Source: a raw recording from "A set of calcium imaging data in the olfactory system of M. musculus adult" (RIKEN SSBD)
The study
In vivo two-photon GCaMP imaging of the adult mouse olfactory system, from sensory neurons to mitral/tufted cells, comparing activity during different kinds of nasal airflow and during odors at several dilutions.

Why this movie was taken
It is one of many trials in a series pairing two odors (guaiacol, acetophenone) with periodic or continuous airflow. This trial is labelled acetophenone 1:100, continuous airflow in place of sniff pulses (both inferred from file labels; the odor itself may be pulsed). The signal is thought to come from mitral/tufted cell dendrites in glomeruli (inferred); the GCaMP variant is not recorded. Both panels show the same 509 x 24 µm strip, 0.66 µm per pixel, enlarged 3x. Top: fluorescence, gray, lightly smoothed. Bottom: dF/F against the mean of 47-52 s, blurred by 4 µm: black no change, red +30%, yellow +80%, white +150% or more, blue -25%, cyan -50%. Detector offset is not subtracted; there is no motion or bleaching correction. Frames are 0.106 s apart, each the mean of 3 scans, covering 47.0-68.8 s of a 76 s recording. Stimulus times are not recorded; onset near 54 s is inferred from other sampled trials.

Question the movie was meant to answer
Does fluorescence along the strip change during the odor period under continuous airflow, and if so where, when and in which direction?

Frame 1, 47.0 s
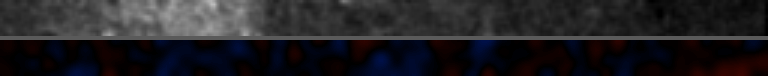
The mouse olfactory bulb is at rest here, several seconds before the inferred odor onset. In the nose, each olfactory sensory neuron expresses one receptor type, and axons carrying the same receptor converge on a few glomeruli. There they release glutamate onto the tufted primary dendrites of mitral and tufted cells, while periglomerular and other interneurons inhibit both the terminals and the dendrites. GCaMP, probably in those dendrites, reports the calcium that enters with synaptic drive and spiking. Sniffing normally delivers odor in pulses, and sensory neurons can also respond to airflow itself. Holding the flow continuous removes that rhythm, so this trial asks whether acetophenone alone raises or lowers activity, and in which glomeruli.

One stretch about 110 µm long has higher resting fluorescence than the tissue on either side, a size that fits one large glomerulus or two adjacent ones. Denser labelled dendrites, more indicator or higher resting calcium could each explain it, so brightness alone does not mean it is active. Calcium shows no organized departure from baseline: small, weak increases and decreases are scattered along the strip without following the bright stretch, as expected of noise. The slight rise at the dim far end is least trustworthy, because a low baseline inflates dF/F.

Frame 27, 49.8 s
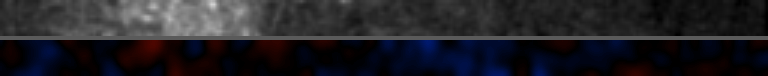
The bulb stays at rest: no part of the strip holds a rise or fall in calcium from 47.0 to 49.8 s. The bright glomerulus-sized stretch keeps its resting fluorescence and fine texture, so the same neuropil has stayed in focus.

Brief, weak rises do appear, and they fill bounded lengths of dim neuropil. A stretch approaching 90 µm long gains about 6 to 9% at 47.5 s and again at 48.1 s, strongest along one edge, and the roughly 95 µm next to it gains about 10% at 48.6 s; each is over within 0.2 to 0.4 s. Mitral and tufted cells of one glomerulus share sensory input and are electrically coupled through their dendritic tufts, so spontaneous activity would move one glomerulus at a time like this. Tissue movement fits less well, because adjacent neuropil does not share the change and the bright stretch does not shift. Its own small dips, about 4% near 47.5 s, are no larger than its usual fluctuation. Because these seconds help define the baseline, dF/F averages near zero by construction; a steady drive from the airflow itself would be hidden.

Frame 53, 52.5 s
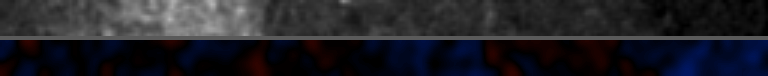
The bulb is still at rest, with no glomerulus gaining or losing calcium in a way that lasts. At 50.8-50.9 s the same roughly 95 µm of dim neuropil that rose at 48.6 s gains about 10% again, with sharp edges, and is back at baseline by 51.0 s. A change that fills one glomerulus-sized length, spares the neuropil beside it and repeats in the same place fits spontaneous firing or a burst of shared sensory input in one glomerulus. At 51.1-51.2 s most of the strip instead dips by 2 to 6%, including both the bright stretch and much of the dim neuropil. Glomeruli with different receptors would not be expected to fall together so briefly, so slight focal movement or a detector fluctuation probably explains that dip better than synaptic inhibition.

At 51.6 s a patch about 25 µm wide brightens beside a thin, faint process in the dim neuropil, but it is gone by 52.1 s. That could be a brief dendritic event or the process shifting in the focal plane. The last moments fall outside the baseline window yet stay near zero, so no response has begun by 52.5 s, which fits the inferred onset near 54 s.

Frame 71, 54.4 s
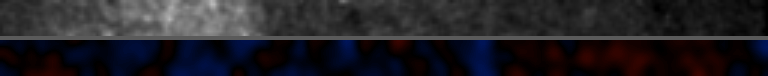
The bulb shows no clear odor response by 54.4 s, just past the inferred onset. That is not yet evidence that these glomeruli ignore acetophenone: odor must still reach the epithelium, dissolve in mucus and open the sensory neurons' cAMP-gated channels before glutamate release can raise dendritic calcium, and the true onset time is uncertain.

The bright glomerulus-sized stretch rises by about 4% at 53.1 s, dips by about 7% at 53.4 s, and then sits mostly 3 to 5% low with its texture unchanged. Interneuron inhibition could lower dendritic calcium this way, but the dip begins before the inferred onset and is hardly larger than earlier fluctuations, so slow focal drift or chance is as likely.

Brief, bounded rises continue elsewhere. The dimmest end gains about 10% at 52.9 s and flickers up again near 53.5 s; the roughly 95 µm stretch that rose at 48.6 and 50.8 s gains about 5% near 53.5 s; and the neuropil beyond it gains about 6% at 54.0 s. Each lasts 0.1 to 0.3 s, as spontaneous glomerular activity would, though a low baseline inflates the values at the dimmest end.

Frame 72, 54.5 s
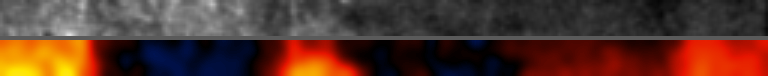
Acetophenone has probably now reached the sensory neurons, and calcium jumps in selected parts of the bulb within about 0.1 s. Three patches, each about 50-60 µm wide, rise together: one at the end of the strip beyond the bright stretch, to about +60%; one just past its opposite edge, to about +35% on average and near +60% in parts; and one at the dimmest end, to about +30%, which its low baseline may exaggerate. Sharp borders fit individual glomeruli cut by the strip, whose mitral and tufted dendrites share receptor-specific glutamate input; electrical coupling may help synchronize them.

The bright stretch between the first two keeps its faint, earlier dip, so high resting fluorescence did not predict responsiveness. Its steady texture also argues against whole-field movement. Its receptors may be insensitive to this odor, or inhibition may offset weak drive. A broader stretch of dim neuropil, short of the dimmest end, rises weakly but evenly by about 10%, above any of its pre-odor flickers, so it may be starting to respond as well.

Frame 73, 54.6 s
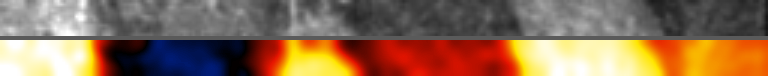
Acetophenone drive is now recruiting another glomerulus and strengthening the first responses. In dim neuropil short of the dimmest end, a sharply bounded region about 90 µm wide climbs from its faint rise of about 10% to about +125% in 0.1 s, clear in raw fluorescence too.

It trails the first three patches by about one frame yet overtakes two of them. Receptor affinity, odor arrival in different parts of the epithelium, or local inhibition could set such a lag. The end patch beyond the bright stretch reaches about +140%, the one past its opposite edge about +75%, with parts above +100%, and the dimmest end about +55%.

Neuropil between responding regions gains about +20 to +25%, from weak input, out-of-focus light or the start of a later response. The bright stretch's core stays slightly below baseline, scarcely deeper than before odor, so active inhibition remains unproven.

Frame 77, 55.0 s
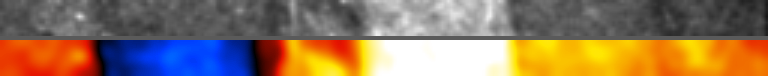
The glomeruli are now following separate time courses: acetophenone drive passes its peak in some while another is recruited late and a third is suppressed. The roughly 100 µm region between the two responding areas surges from about +25% to about +200% by 54.9-55.0 s, and is still near +150% at 55.1 s; its size, borders and amplitude show a slower-starting glomerulus rather than stray light. The end patch, near its peak at 54.6-54.7 s, drops to about +40%, and the dim-neuropil glomerulus peaks around 54.7-54.8 s, then falls to about +70%. Falls this fast mean that drive itself has dropped, either because a pulse of odor has passed or because interneurons cut it short.

The bright stretch darkens progressively to about -20 to -25%, too fast for bleaching, and its borders hold, which argues against movement. Lateral inhibition could do this, but so could loss of ongoing sensory drive. In a periodic-airflow trial of this same strip, this glomerulus rose and fell with each airflow pulse before any odor, so steady airflow may be driving it here. In other imaging, suppressed mitral/tufted calcium was nearly always matched by reduced glutamate input (PMC8059884), which favours lost drive somewhat.

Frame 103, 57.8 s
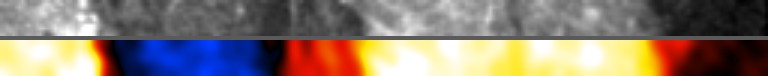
Acetophenone drive now reaches the bulb as a regular train, and several glomeruli rise and fall about every 0.6 s. The end patch peaks near +150% at 55.3, 55.9, 56.5, 57.1 and 57.7 s and sinks to about +30 to +40% between, so each burst largely clears before the next. The dim-neuropil glomerulus follows by about 0.1 s and the slow-starting one by about 0.2 s. The slow-starting one's lows lift from about +80% to +115%, as expected when calcium from one burst has not cleared before the next.

None of these glomeruli showed this rhythm before odor, which argues against breathing or heartbeat. The period matches the artificial sniff used in periodic trials, and guaiacol trials with continuous airflow also pulse only during odor, so odor was probably delivered in pulses. Fixed lags between neighbours argue against shared tissue motion.

Two responses fade with repetition: the dimmest end falls from about +60% to +5 to +10%, and the patch past the bright stretch peaks lower each time, from about +95% to about +40%, through adaptation or growing inhibition. The bright stretch is deepest, about -25%, at 55.6-56.2 s, then carries the same rhythm inverted: it dips as the slow-starting glomerulus peaks and recovers to about -5% by 57.6 s between bursts.

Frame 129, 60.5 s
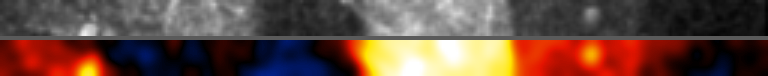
Acetophenone drive still pulses through the bulb every 0.6 s, but the glomeruli are parting ways. The end patch keeps its strength, peaking near +145 to +150% at 58.3, 58.9, 59.5 and 60.1 s with lows of about +30 to +45%. The dim-neuropil glomerulus weakens slowly, its peaks falling from about +130% to +110%, as mild adaptation would produce. The slow-starting glomerulus between them stays above about +115% even at its lows, probably because its sensory drive is stronger or its calcium clears more slowly.

The bright stretch mirrors these bursts more and more clearly. It returns nearly to baseline in each pause, at 58.8, 59.4, 60.0 and 60.6 s, and falls to about -20% in between, reaching its low about 0.15 s after the end patch peaks and together with the slow-starting glomerulus. Lateral inhibition that tracks its neighbours' activity fits, and so does loss of tonic input during each odor pulse; the timing alone cannot separate them.

A round spot about 10 µm wide, perhaps a cell body, keeps more calcium than the surrounding neuropil during the lows. The patch past the bright stretch peaks at only about +20% by the end and falls slightly below baseline between bursts, consistent with adaptation or growing inhibition.

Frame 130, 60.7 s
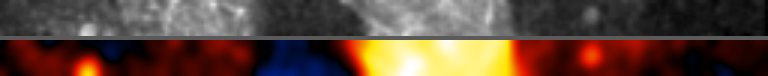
Acetophenone drive is still ebbing in the fluctuating glomeruli. The end patch slips from about +20% to +10%, and the dim-neuropil glomerulus from about +30% to +15%, both now lower than in any pause since the odor began. The next burst was due about now and has not appeared. This could be one weak or late pulse or the odor ending; only the following moments would tell them apart.

The bright stretch moves the opposite way again, from about baseline to about +10%, as expected if inhibition lifts, or tonic drive returns, when its neighbours quieten. An overshoot of about 10% is too small to establish rebound excitation.

The slow-starting glomerulus stays mostly above +100% beside that rapid fall, so sustained drive or slower calcium clearance must hold it up. The round spot and a similar one at the end patch's inner border also outlast the surrounding neuropil, perhaps cell bodies, where calcium often clears slowly. The patch past the bright stretch stays slightly below baseline.

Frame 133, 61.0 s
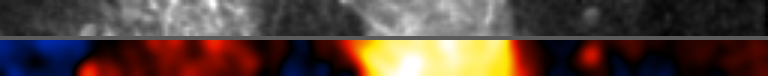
Acetophenone drive has drained out of the fluctuating glomeruli. The end patch slides from about +10% through zero to about -6% by 61.0 s, and the dim-neuropil glomerulus settles near baseline by 60.9 s. Bursts had come every 0.6 s, and the one due at about 60.7 s has failed to arrive, so the odor train has probably ended. Falling below the pre-odor level suggests inhibition outlasting excitation, or reduced tonic input after strong drive.

The bright stretch keeps rising, to about +15% across its core. Holding and growing over several frames, this overshoot is more convincing than at 60.7 s; release from lateral inhibition with some rebound, or returning tonic drive that briefly exceeds its earlier level, would explain it.

The slow-starting glomerulus stays above +100% with little decline, but its 0.6 s ripple is gone. Slow calcium clearance alone fits that poorly, so continuing input or persistent dendritic firing is more likely. The two probable cell bodies decay steadily but still outlast their surrounding neuropil.

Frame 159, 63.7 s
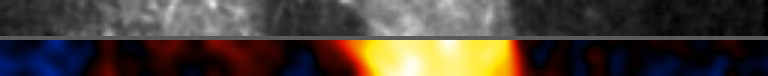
The acetophenone response is over in most of this strip. The end patch and the dim-neuropil glomerulus show no renewed burst in 2.7 s, when four or five would have been due, so the odor has almost certainly stopped driving them. The end patch instead sinks to about -15 to -17% around 61.5-62.2 s, then recovers to about -7% by 63.7 s. Over the same period the bright stretch's overshoot reaches about +20% at 61.2 and again at 61.9 s and fades to about +5 to +10%. The opposite aftereffects could reflect outlasting inhibition in the end patch and rebound, or returning tonic drive, in the bright stretch.

The slow-starting glomerulus declines only slowly and smoothly, from about +120% to +110%. The round, probable cell body loses its calcium over about 2 s, so slow clearance alone is even less likely to explain this. High-affinity receptors still detecting residual odor, or self-sustained dendritic firing, could maintain it. In other imaging, glutamate input to some glomeruli also returned slowly to baseline after odor offset (PMC8059884), so persistent input is plausible.

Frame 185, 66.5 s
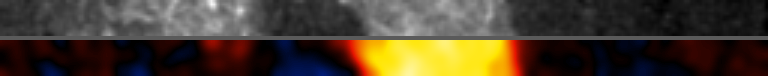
The strip is settling back toward its pre-odor state, with one glomerulus still strongly active. The end patch's suppression lifts, from about -5% to baseline by 66.5 s, so whatever held it down, outlasting inhibition or lost tonic input, has worn off. The bright stretch keeps a weak overshoot of about +10% until about 65 s, then falls to about +4%.

The slow-starting glomerulus keeps easing at about the same gentle pace as since the bursts stopped, from about +105% to +90%, while its borders hold. More than five seconds after its neighbours fell silent, such a slow decline fits lingering odor at high-affinity receptors or slowly waning dendritic firing; bleaching could add a little. The narrow neuropil between it and the bright stretch, the patch that was among the first to respond, slips from about baseline to 3 to 4% below it, too little to call inhibition. The dim-neuropil glomerulus shows no renewed response.

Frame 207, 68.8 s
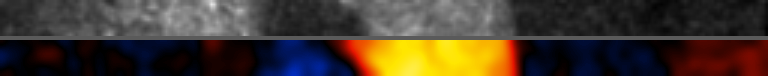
The bulb ends this clip with activity persisting in one glomerulus while most others have returned to rest. The slow-starting glomerulus holds its sharp borders and declines steadily, from about +90% to +75%, with core and flanks fading in proportion. A whole glomerulus fading together fits waning shared input, such as residual odor leaving the receptors, or waning dendritic firing coupled across its tufts.

The end patch and bright stretch are near baseline, so both aftereffects have worn off. The neuropil between the bright stretch and the active glomerulus, the patch that was among the first to respond, drifts down from about -4% to -10%. Inhibition from its active neighbour is possible, but that neighbour is weakening as the dip deepens, so slow recovery after strong drive or focal drift is at least as likely. The dim-neuropil glomerulus flickers between baseline and weakly negative, and the dimmest end is weakly raised; low baselines make both uncertain.

Under nominally continuous airflow, acetophenone therefore appears to evoke glomerulus-specific excitation, suppression and persistence, with excitation arriving in 0.6 s bursts, although this single trial cannot separate odor from airflow or establish inhibition.

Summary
In the olfactory bulb, sensory neurons sharing one receptor drive the dendrites of mitral and tufted cells in a few glomeruli, while interneurons inhibit those terminals and dendrites. GCaMP, probably in the dendrites, showed no lasting calcium change from 47.0 to 54.4 s, only brief rises of about 10% or less in glomerulus-sized stretches. At 54.5 s three patches rose within about 0.1 s. A dim-neuropil glomerulus followed at 54.6 s, and a slower-starting one beside it reached about +200% by 55.0 s. Meanwhile the glomerulus-sized stretch with the brightest resting signal fell to about -20 to -25%.

Drive then came in ten bursts about 0.6 s apart, the last at 60.1 s. The end patch repeated at full strength, the dim-neuropil glomerulus weakened slightly, and the patch past the bright stretch and the dimmest end faded. From 60.6 s the bursts stopped, probably because odor ended. The end patch dipped to about -17% and the bright stretch overshot by about 20%; both aftereffects wore off by 66.5-68.8 s. The slow-starting glomerulus stayed active but declined steadily from about +120% to +75%.

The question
Yes, fluorescence changes during the inferred odor period, in both directions and by location. Excitation begins at 54.5 s in three patches, then spreads to the dim-neuropil and slow-starting glomeruli by 54.8 s; the bright stretch is suppressed by 55.0 s. The 54.4 and 57.8 s frames show the contrast; 61.0 s shows most responses ended and the bright stretch reversed; 68.8 s shows one persisting. Sharp borders, opposite signs and steady texture argue against movement or bleaching.

The movie answers where, when and which direction clearly, but attribution to acetophenone only partly: stimulus times are unrecorded and this is one trial. Guaiacol in the same strip excites the bright stretch instead, which supports an odor-specific cause.

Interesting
1. The bright stretch dips with each burst in its neighbours, recovers nearly to baseline in the later pauses, then overshoots to about +20% at 61.9 s. This could be lateral inhibition with rebound, or loss and return of tonic drive. In a periodic-airflow trial this glomerulus followed airflow without odor, and other work found little evidence that lateral inhibition suppresses mitral/tufted calcium (PMC8059884), so lost drive deserves equal weight. I am confident of the pattern, unsure of the cause. Imaging sensory terminals, or blocking GABA receptors locally, would help separate them.

2. The slow-starting glomerulus outlasts its neighbours by more than seven seconds. Residual odor at high-affinity receptors or self-sustained dendritic firing could explain it. It also outlasts odor in the acetophenone and guaiacol companion trials, so persistence is a habit of this glomerulus rather than of one trial. Lower odor doses, measured odor clearance and terminal imaging would test the cause.

3. Responses pulse every 0.6 s although airflow is labelled continuous. The rhythm is absent before and after odor, here and in two guaiacol trials with continuous airflow, and matches the artificial sniff period of the periodic trials, so pulsed odor delivery is the likely source rather than breathing. Within each cycle the slow-starting glomerulus trails the end patch by about 0.2 s. I am confident of the period, fairly sure of its source; odor-valve and airflow recordings would decide.

